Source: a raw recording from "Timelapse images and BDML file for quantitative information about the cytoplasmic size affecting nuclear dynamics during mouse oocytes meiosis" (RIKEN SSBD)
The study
The authors followed mouse oocytes with normal, experimentally halved or doubled cytoplasm through meiosis I by 3D confocal time-lapse, to test how cytoplasm size affects the acentrosomal spindle and chromosome alignment.

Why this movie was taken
It is one of several recordings in a kinetochore-tracking set made to follow chromosome alignment. Whether this oocyte's cytoplasm was normal, halved or doubled is not recorded. Magenta is chromosomes (H2B-mCherry); green is kinetochores (2mNeonGreen-CENP-C). The spindle is unlabelled and may be seen side-on, tilted or end-on. The field is about 30 µm wide (0.119 µm per pixel), smaller than the cell. There are 61 frames, listed as 3 min apart, 0 to 180 min from the first frame shown. Time of nuclear envelope breakdown is unknown, and the recording may cover only part of meiosis I. Each frame is a maximum projection of 17 planes 1 µm apart, so depth is lost; contrast is fixed. There are no timestamps. The series was reversed to match companion series, and its direction could not be confirmed. Whole-field shifts may be microscope re-centring.

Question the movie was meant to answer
How do the chromosomes and their kinetochores move and arrange themselves over time, and does the position of any chromosome differ from the rest?

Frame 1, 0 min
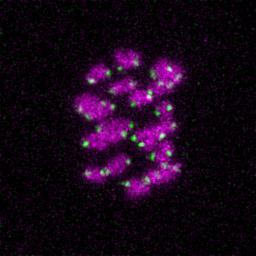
A mouse oocyte in meiosis I carries 20 bivalents, each a pair of homologous chromosomes held together by crossovers and arm cohesion. H2B-mCherry marks their chromatin and 2mNeonGreen-CENP-C their kinetochores. Sister kinetochores normally act together, so each bivalent should show about one focus per homologue, at opposite ends. Mouse oocytes lack centrosomes: many microtubule-organizing centres build the spindle, here unlabelled, and sort themselves into two poles. In other work, bivalents first gather in a belt around the forming spindle, then biorient and congress to the equator, with many attachments corrected over hours. The experiment asks whether cytoplasm size changes this alignment, and whether any chromosome is left out; this oocyte's size class is unrecorded.

The chromosomes are now condensed and several are individually resolved, but they form no tight plate. They spread over roughly 17 by 13 µm, with a chromatin-poor gap through part of the middle. Many bivalents carry foci at opposite ends and lie roughly parallel, which suggests that opposing spindle forces already pull on homologues along a shared axis, probably in prometaphase. The gap could be the inside of a belt seen tilted. Overlap in the projection prevents a full count, and no single chromosome is clearly an outlier yet.

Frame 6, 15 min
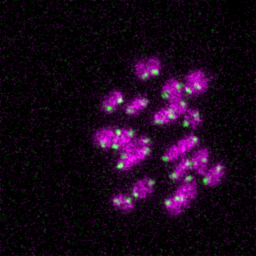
The bivalents stay oriented and become easier to tell apart, but they do not congress. Many homologue kinetochores keep opposite ends of their bivalent along a shared axis, which suggests sustained opposing pulls, probably from an established bipolar spindle. This axis and the whole chromosome array turn together by roughly 10°, so the spindle probably rotates as a unit. The larger common displacement between 12 and 15 min could be re-centring.

Within the array, neighbours mostly hold their relative positions. By 9 min one bivalent on the lower right flank is clearly distinct from its overlapping neighbours, though a depth change could contribute.

The bivalents at the two ends of the array keep their kinetochores on the inner side, with chromatin bulging outward. This supports a belt around the spindle: kinetochores engage microtubules inside while arms are probably excluded outward. The remaining central gap fits a tilted belt or incomplete alignment; no chromosome is yet a convincing outlier.

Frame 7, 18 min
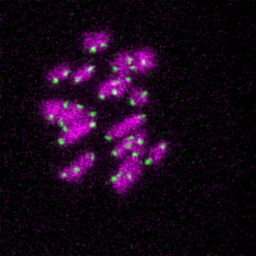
The spindle probably keeps its chromosomes under tension from both poles, and several bivalents now appear more stretched. The long bivalent beside the central gap extends from about 4.1 to 4.8 µm between its homologue kinetochores, and at least one in the large cluster lengthens from roughly 3.5 to 4.2 µm. Smaller bivalents near the top of the array hardly lengthen. Stronger poleward pulling on cohesion-linked homologues could explain this, but bivalents tipping into the focal plane would also separate their foci in projection, and the unconfirmed time direction would turn stretching into relaxation.

Neighbours also shift by under a micrometre: the two lowest bivalents on the left now overlap, as do two at the upper right. The array does not clearly keep rotating. Its common displacement of about 7 µm leaves the layout intact, so it is probably re-centring. The gap persists and the end bivalents remain in place, so congression has not visibly advanced and there is still no clear outlier.

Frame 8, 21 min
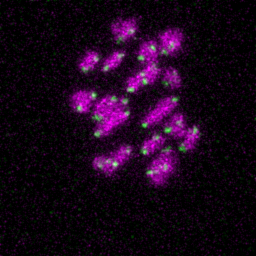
The spindle probably turns again as a unit while individual bivalents shift inside it. After the shared displacement of about 4 µm, probably re-centring, the array has rotated counterclockwise by roughly 5°. The long bivalent beside the central gap turns about 9° but keeps its 4.8 µm between homologue kinetochores, and the lowest bivalent of the left cluster stays near 4.2 µm. The extension reported at 18 min therefore persists, as expected if opposing poleward pulls are sustained against cohesion.

The clearest local change is below the long bivalent: two overlapping bivalents separate, shifting roughly 1 µm each in opposite directions, largely along the shared axis. Unequal poleward forces could produce this, although overlapping foci make the pairing uncertain. The leftmost bivalent also comes clear of its cluster, about 0.6 µm outward, without its kinetochores spreading; sliding within the belt or a depth change could explain that.

The gap remains, so the bivalents are mobile without visibly congressing. None is yet a convincing outlier.

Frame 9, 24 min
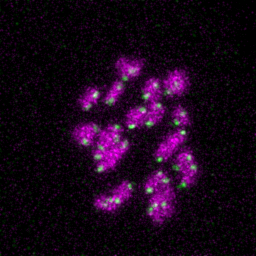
The bivalents' shared axis turns again while the chromosome layout does not follow. Most homologue pairs pivot about 8-15° counterclockwise, but the array itself shows no matching rotation after a common displacement of about 4 µm, probably re-centring. The spindle's pulling axis may therefore have swung or tilted in depth, rather than the whole assembly turning rigidly in plane.

The long bivalent shortens from about 4.7 to 4.2 µm between its homologue kinetochores, so the extension noted at 21 min is not steadily maintained. Several others shorten slightly, but the paired bivalents above the gap do not, and instead slide further apart from each other. Fluctuating tension or tipping in depth could explain this mixture.

The long bivalent also shifts nearly 1 µm away from the left cluster, widening the gap, and its right-hand neighbour moves outward to overlap the flank bivalent. Outward movement around a persistent gap fits a tilted belt more than congression. No chromosome stands apart convincingly.

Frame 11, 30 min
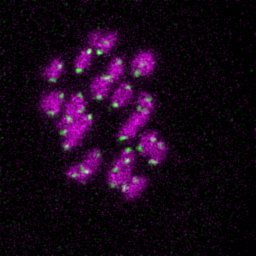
The spindle keeps its bivalents oriented but lets them slide past one another. After allowing for the shared displacement, mostly after 27 min and probably re-centring, two side-by-side bivalents above the central gap move about 1.5 µm relative to each other, largely along the homologue axis and mainly by 27 min. The left one ends almost end-to-end with the bivalent above it. The small bivalent on the right then drops about 1.2 µm onto the long bivalent's upper end. Unequal poleward or arm-directed forces could drive such sliding, but a tilt in depth could also produce it.

The long bivalent holds near 4.1 µm between its homologue kinetochores, while a small one near the top extends from about 1.9 to 2.6 µm, so changes in stretch or tilt are not uniform across chromosomes.

At the bottom, one bivalent comes clearer of its neighbours and lies slightly outward. The gap persists, so oriented pairs still do not visibly congress, and none is a convincing outlier.

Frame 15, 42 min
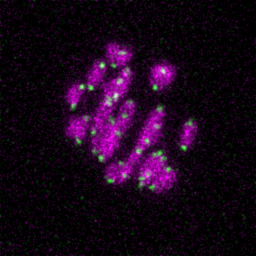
The spindle probably tips so that its pole-to-pole axis lies nearer the imaging plane. Separable bivalents at the upper and left edges all show wider homologue kinetochore spacing: the leftmost from about 2.4 to 2.9 µm, the upper-left one from 1.8 to 2.5 and the rounded upper-right one from 1.3 to 2.1. Such a shared increase suggests tilt more than bivalent-by-bivalent stretch, although rising tension could contribute. The layout also turns about 12° counterclockwise after 36 min, with homologue axes following by less.

Over the same minutes the central gap largely closes into narrow slits, as the small bivalent above it overlaps the left cluster and the lower-left pair meets the long bivalent's lower end. A belt turning more edge-on would do this, so it need not mean congression; bivalents still lie end-to-end along the axis.

Two bivalents become isolated. The rounded one separates first: a gap of about 1 µm surrounds it by 33 min and nearly 2 µm by 42 min, when its nearest neighbour lies roughly 5 µm away centre to centre. The flank bivalent comes clear between 36 and 39 min, helped by its neighbour's shift into the lower cluster. Its kinetochores stay at opposite ends near the shared axis, so it looks bioriented and displaced mostly sideways. The rounded one's foci also lie along that axis, but toward the side facing the group. These are the first candidate outliers.

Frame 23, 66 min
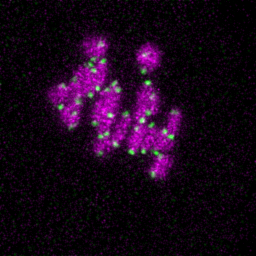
The spindle keeps its bivalents paired and oriented but reshuffles them while the whole assembly turns roughly 10° counterclockwise, homologue axes and layout together. The flank bivalent's isolation at 42 min does not last. It comes back beside the lower-right cluster by about 51-54 min and overlaps it at 66 min, holding about 3 µm between its homologue kinetochores. It therefore probably remained bioriented while sliding sideways, although depth could hide part of the path.

One bivalent of that cluster does the opposite. It emerges below by 57 min and lies mostly beyond the cluster along the homologue axis at 66 min, still with kinetochores at both ends. Imbalanced poleward pulling could produce this, as could the tilt of the belt; overlap within the cluster hides which of its members this is.

The rounded upper-right bivalent is the more persistent candidate, but it is not apart throughout. Another bivalent draws close beneath it until the two meet end to end at 60 min. A gap of almost 2 µm reopens by 63 min and about 1 µm remains at 66 min, so the contact is brief. Their meeting along the homologue axis shows that it shares the group's column in projection and could be just the end of the belt.

Elsewhere, the left-edge bivalents close up by 51 min, and the lower-left pair draws alongside the middle group by 66 min. This local gathering could be partial congression, but several tiers remain and no single plate has formed.

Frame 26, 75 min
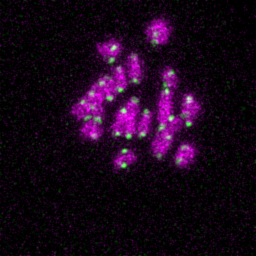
The spindle probably tips back out of the imaging plane and turns about 8° counterclockwise, opening the belt toward view. Two well-isolated bivalents shorten progressively along the shared axis: the narrow one right of the middle group falls from about 3.8 to 2.7 µm between its homologue kinetochores, and the one emerging above that group falls from 3.6 µm at 69 min to 2.7. Lost tension could shorten bivalents too, but the simultaneous widening of spaces around the middle group favours tilt.

At the lower margin, one bivalent leaves the middle group by 75 min, so the gathering noted at 66 min was probably mostly projection. The lower-right bivalent also becomes fully separate, with kinetochores still at opposite ends.

The rounded upper-right bivalent now lies roughly 5 µm centre-to-centre from its nearest neighbours, both foci toward its inner side. It remains the best outlier candidate, but other peripheral bivalents separate too, so belt tilt may exaggerate its isolation. No compact plate has formed.

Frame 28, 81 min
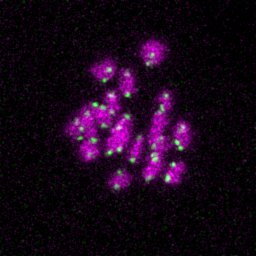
The spindle's pulling axis probably swings back, reversing the 75 min turn. Several isolated bivalents, including the narrow one and the lowest, pivot about 5-10° clockwise, while the array itself does not clearly rotate. Homologue kinetochore spacing stays near 2.7 µm in the narrow bivalent, so the shortening seen by 75 min has paused there. The shared displacement of about 2.6 µm could be drift or re-centring.

Neighbours continue to slide along the axis. The narrow bivalent slips progressively about 1.2 µm downward beside the middle group, and after 78 min the two bivalents above that group slide roughly 1 µm apart, opening a clear space. Unequal poleward or arm-directed forces could do this, as could changes in depth.

The right-flank bivalent shows two lower foci about 0.8 µm apart, perhaps resolved sister kinetochores, though an overlapping bivalent is possible.

The rounded upper-right bivalent remains isolated, about 5 µm from its nearest neighbour, its kinetochores still inward. It has neither joined the others nor moved clearly farther away, and no plate forms.

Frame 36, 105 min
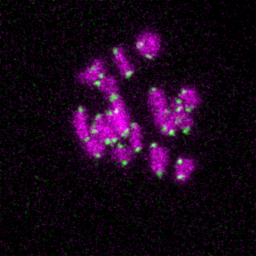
The spindle probably tips toward the line of sight and back while its pulling axis swings much further than before. From about 84 min the narrow bivalent, the small upper one and the lower-right ones turn roughly 20-30° counterclockwise, while the array's layout rotates by under 10°. Spacing between homologue kinetochores first falls, in the small upper bivalent from about 2.5 to 1.8 µm by 87 min and in the narrow one from 2.7 to 2.1, then recovers to about 3 µm in both by 105 min. Such shared foreshortening favours tilt over lost tension, and an axis seen so steeply would make a modest swing look larger, though tension could contribute.

The bivalents also change neighbours. The right-hand column breaks up as its two upper bivalents slide side by side by 93 min, and the lowest bivalent joins the middle group by 102 min. This could be local congression, but an open gap and end-to-end chains persist, so no plate exists. The right flank resolves into two bivalents by 93 min, so the extra focus at 81 min was probably overlap, not resolved sisters.

The rounded bivalent's kinetochores turn the same way, suggesting attachment to the same spindle. The small upper bivalent moves outward beside it, bringing its nearest neighbour to under 3.5 µm at 96-99 min, with only a narrow gap between them, and still under 4 µm at 105 min. It remains peripheral but is no longer alone at that edge.

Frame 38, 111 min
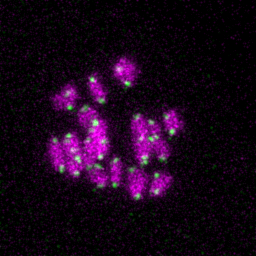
The spindle probably brings its lower bivalents side by side while the rest of the belt stays loose. After allowing for a shared displacement of about 4 µm, probably re-centring, the narrow bivalent slips about 1 µm downward and the lowest-right one rises about 1.4 µm. With their two neighbours they now make a staggered row across the homologue axis, its spread along that axis roughly halved from nearly 5 µm. Balancing poleward and arm-directed forces could produce such local alignment, but a belt tilting edge-on would also flatten this rim in projection.

Elsewhere, neighbours separate. The upper-right bivalent comes clear of its cluster by 108 min, and the upper-left one parts from the chain below it by 111 min. The narrow and small upper bivalents pivot back about 7-13° clockwise, while others hold their angle, so individual bivalents rather than the whole axis are turning.

The central gap persists, and the rounded bivalent stays about 4 µm from its nearest neighbour: still peripheral, without moving farther away.

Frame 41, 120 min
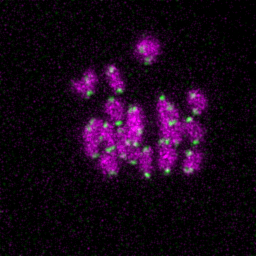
The bivalents probably circulate around their belt while the spindle keeps its pulling axis. After allowing for a shared displacement of about 3.5 µm, probably re-centring, the layout turns roughly 7° counterclockwise, but separable homologue pairs show no matching turn. A tilted spindle revolving about its own long axis would do this, though bivalents sliding independently could also contribute.

The main group draws closer together, from about 11 to 9 µm along the axis, and the central gap narrows from about 2.7 to 1.6 µm. The lower bivalent rises to meet the right-hand column, while one slips out below the left cluster by 117 min, extending the lower row. This could be partial congression or a belt turning more edge-on; end-to-end chains remain, so no plate has formed.

The rounded bivalent again lies about 5 µm from its nearest neighbour, up from 4, mainly through separation along the axis by 117 min. Its kinetochores still face inward, so it remains the best outlier candidate.

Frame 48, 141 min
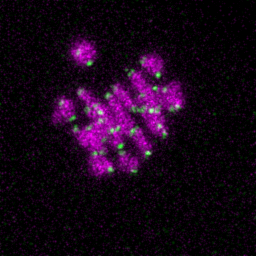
The spindle, or the whole oocyte with it, probably turns as a unit; the cortex lies outside the field, so the two cannot be told apart. The bivalents' shared axis turns counterclockwise by roughly 20-40° in most separable pairs, and the chromosome layout turns with it by about 35°, progressively from 123 min. The rounded bivalent and the outlying ones on either flank all keep their places around the group. This matching turn differs from the 120 min interval, when layout and axis moved separately. Homologue kinetochore spacing also widens around the edge, from about 1.9 to 2.5 µm in the upper-right bivalent and 1.6 to 2.2 in the left one, so the axis probably tips into the imaging plane as well, though tension could contribute.

Inside the rotating array, bivalents still slide. The two lower ones on the right flank overlap by 126 min, a lower arc forms and then breaks up by 132 min, and the central gap closes to slits by 141 min. A belt turning more edge-on would close the gap in this way. Upper and lower tiers still span about 9 µm along the axis, so closer packing has not produced a plate.

The rounded bivalent stays about 5 µm or more from its nearest neighbour at the end, displaced largely along the homologue axis. Its kinetochores turn the same way as the others, though only by about 10-15°, suggesting it is attached but off the equator toward one pole, although a tilted belt could still exaggerate this.

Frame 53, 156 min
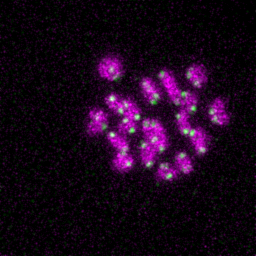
The spindle probably tips its pole-to-pole axis toward the optical axis, mainly after 150 min, so the bivalent belt is now seen more nearly end-on. Isolated bivalents around the whole edge foreshorten together: between homologue kinetochores, the upper-right one falls from about 2.4 to 1.4 µm, the far-right one from 2.5 to 1.0 and the lowest from 2.5 to 1.3. Lost tension could shorten them, but the array also opens out and the central gap reappears, which favours tilt. The closer packing at 141 min was therefore largely projection. Roughly 19 bivalents can now be told apart, close to the expected 20, and homologues remain paired, with no sign of anaphase.

The homologue axis also turns about 10-15° clockwise, mostly by 153 min, while the layout hardly rotates.

The rounded bivalent's foci close to about 1.1 µm and its nearest neighbour now lies about 4 µm away, down from over 5. An offset toward one pole would foreshorten this way, but two right-hand bivalents now stand nearly as far apart, so its isolation is less exceptional.

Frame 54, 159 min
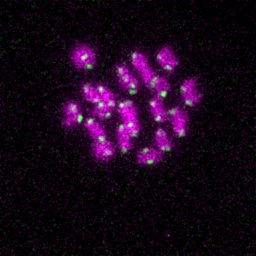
The spindle probably begins to tip partly back toward the imaging plane, so the foreshortening seen by 156 min starts to reverse on the right side. Homologue kinetochore spacing widens there: the far-right bivalent goes from about 1.0 to 1.7 µm, the upper-right one from 1.3 to 1.7 and the one above the lowest from 1.5 to 2.0. The left-edge pair and the right-hand column hardly change, so local differences in tension or tilt also contribute.

After allowing for a shared displacement of about 3 µm, probably re-centring, the layout turns roughly 5° counterclockwise, while several homologue pairs pivot 5-10° clockwise. The bivalents are therefore probably circulating around the tilted belt rather than turning rigidly in plane. On the right flank, one bivalent slides nearly 1 µm up and outward, coming clear of its neighbour.

The rounded bivalent stays just over 4 µm from its nearest neighbour, its homologues still paired: peripheral, but neither rejoining nor receding. No plate or anaphase is visible.

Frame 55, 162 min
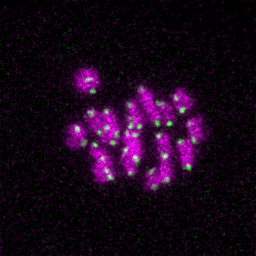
The spindle probably continues tipping back toward the imaging plane, so the belt turns more edge-on. Homologue kinetochore spacing now widens in many separable bivalents on both sides: roughly 1.5 to 1.8 µm at the left edge, 2.9 to 3.2 on the right flank and 1.8 to 2.4 at the top of the right-hand column. The upper-right one does not follow, but such a widely shared change favours tilt, though rising tension could contribute. Homologue axes also pivot about 5-12° clockwise, and the layout turns the same way by roughly 6°.

After a shared displacement of about 3 µm, probably re-centring, the upper and right-hand bivalents move about 1-2 µm closer to the lower ones. The narrow bivalent meets the middle chain, and the two lowest on the right draw side by side. Projection could produce much of this; end-to-end chains persist, without a plate.

The rounded bivalent keeps its distance, still nearly 5 µm from its nearest neighbour. It already lay farther along the homologue axis than the upper-right bivalent, and that lead grows by about 2 µm to more than 4 µm. Turning of the layout accounts for roughly half of the gain, because the two stand at opposite sides of the array. This fits an attached bivalent offset toward one pole, but adds only modest support for it.

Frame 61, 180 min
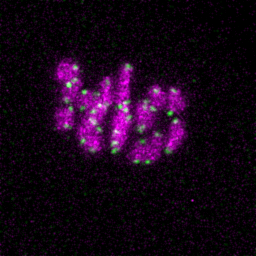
The spindle's chromosomes flatten into the narrowest band seen so far while their pulling axis swings. Along the homologue axis the central 90% of chromatin shrinks from about 11.5 to 8.6 µm, and the kinetochores from about 10 to 9 µm, while the spread across the axis stays near 13-14 µm. This could be partial congression, but a wide belt turning edge-on would flatten in projection too, and the far-right pair's kinetochore spacing growing from about 1.9 to 2.7 µm fits such a tilt as well as rising tension. Isolated homologue pairs turn about 25-30° clockwise, mostly between 174 and 177 min, but the layout hardly follows.

The rounded bivalent loses its isolation before that swing. Its nearest neighbour slides out of the left cluster, and the distance between them shrinks from about 5 µm to about 3 µm by 174 min, when they touch; they still do at 180 min. The rounded bivalent also draws closer to the middle group, and the upper middle bivalent now reaches as far along the axis. This weakens the 162 min case for a unique offset toward a pole, although projection could create the contact, and reversed time would make it a departure.

End-to-end chains and right-side gaps persist within the band, so the recording ends with a loose, staggered arrangement rather than a compact plate, and without anaphase.

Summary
The oocyte's spindle holds paired, mostly bioriented homologues without gathering them into a compact plate during these 180 min. From 0 min, condensed bivalents carry CENP-C foci at opposite ends along a roughly shared axis, which suggests a bipolar spindle pulling against cohesion and crossovers. Their layout around a central gap fits the prometaphase belt known from other mouse oocyte work (PMC12457643), seen tilted.

Bivalents slide past one another by 1-2 µm, swap neighbours and change stretch. Beneath short swings, the assembly turns mostly one way: by 141 min the homologue axis has turned roughly 100-110° counterclockwise and the layout about 85°, unevenly and not always together. They turn together by about 35° between 120 and 141 min, from rotation of the spindle or of the whole oocyte. The axis then swings back by roughly 50° by 180 min while the layout stays put. The gap closes near 42 and 141 min and reopens by 75 and 156 min, so much of the apparent gathering is probably belt tilt. Chromatin spread along the axis rises and falls, is largest near 105 min, and reaches its minimum at 180 min, when the bivalents form a loose, staggered band. That last narrowing could be partial congression or an edge-on view. No anaphase occurs. With time direction unconfirmed, gains and losses of order could be reversed.

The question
The movie answers this partly. Most bivalents stay paired and oriented but keep moving, both with the assembly and relative to neighbours, and no frame shows a compact plate.

One rounded bivalent differs for much of the movie. It lies against others at 24 min, comes clear by 33 min, and at its most isolated (42-45, 69-81 and 114-144 min) mostly stands about 5-6 µm from its nearest neighbour. The isolation is interrupted: it meets another bivalent at 60 min, has one within about 3.5 µm at 96-108 min, nearly touches one at 150-153 min, and touches one from about 174 to 180 min. Its kinetochores turn with the rest, so it is probably attached and at times off the equator. Projection cannot separate a poleward offset from the edge of a tilted belt. The oocyte's size class is unrecorded, so this cannot be linked to cytoplasm size.

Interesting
1. Oriented bivalents remain staggered for 3 h. Biorientation and congression may be separable here, with weak arm-directed or length-dependent forces letting bivalents slide. Orientation is fairly certain; the mechanism is a guess. Three-dimensional tracking with labelled spindle poles, and inhibition of chromokinesins or kinesin-8, would test it.

2. The assembly keeps turning in one direction for over 2 h, yet layout and homologue axis sometimes turn separately (120 and 159 min). An unanchored spindle could rotate, and one revolving about its own long axis could carry the belt round, but a rolling oocyte, independent sliding or tilt could each explain part of it. The turn is well measured; its cause is uncertain. Imaging the cortex with labelled microtubules and organizing centres, then perturbing actin, would show what rotates and what drives it.

3. Several edge bivalents, notably the rounded one at 81 min, keep both kinetochores inward and chromatin outward. Kinetochores may engage microtubules on the inside while arms are excluded from the spindle. The arrangement is visible but depth-limited, so confidence is moderate. Imaging microtubules in 3D, with kinetochore-microtubule attachment disrupted, would test whether it depends on attachment.

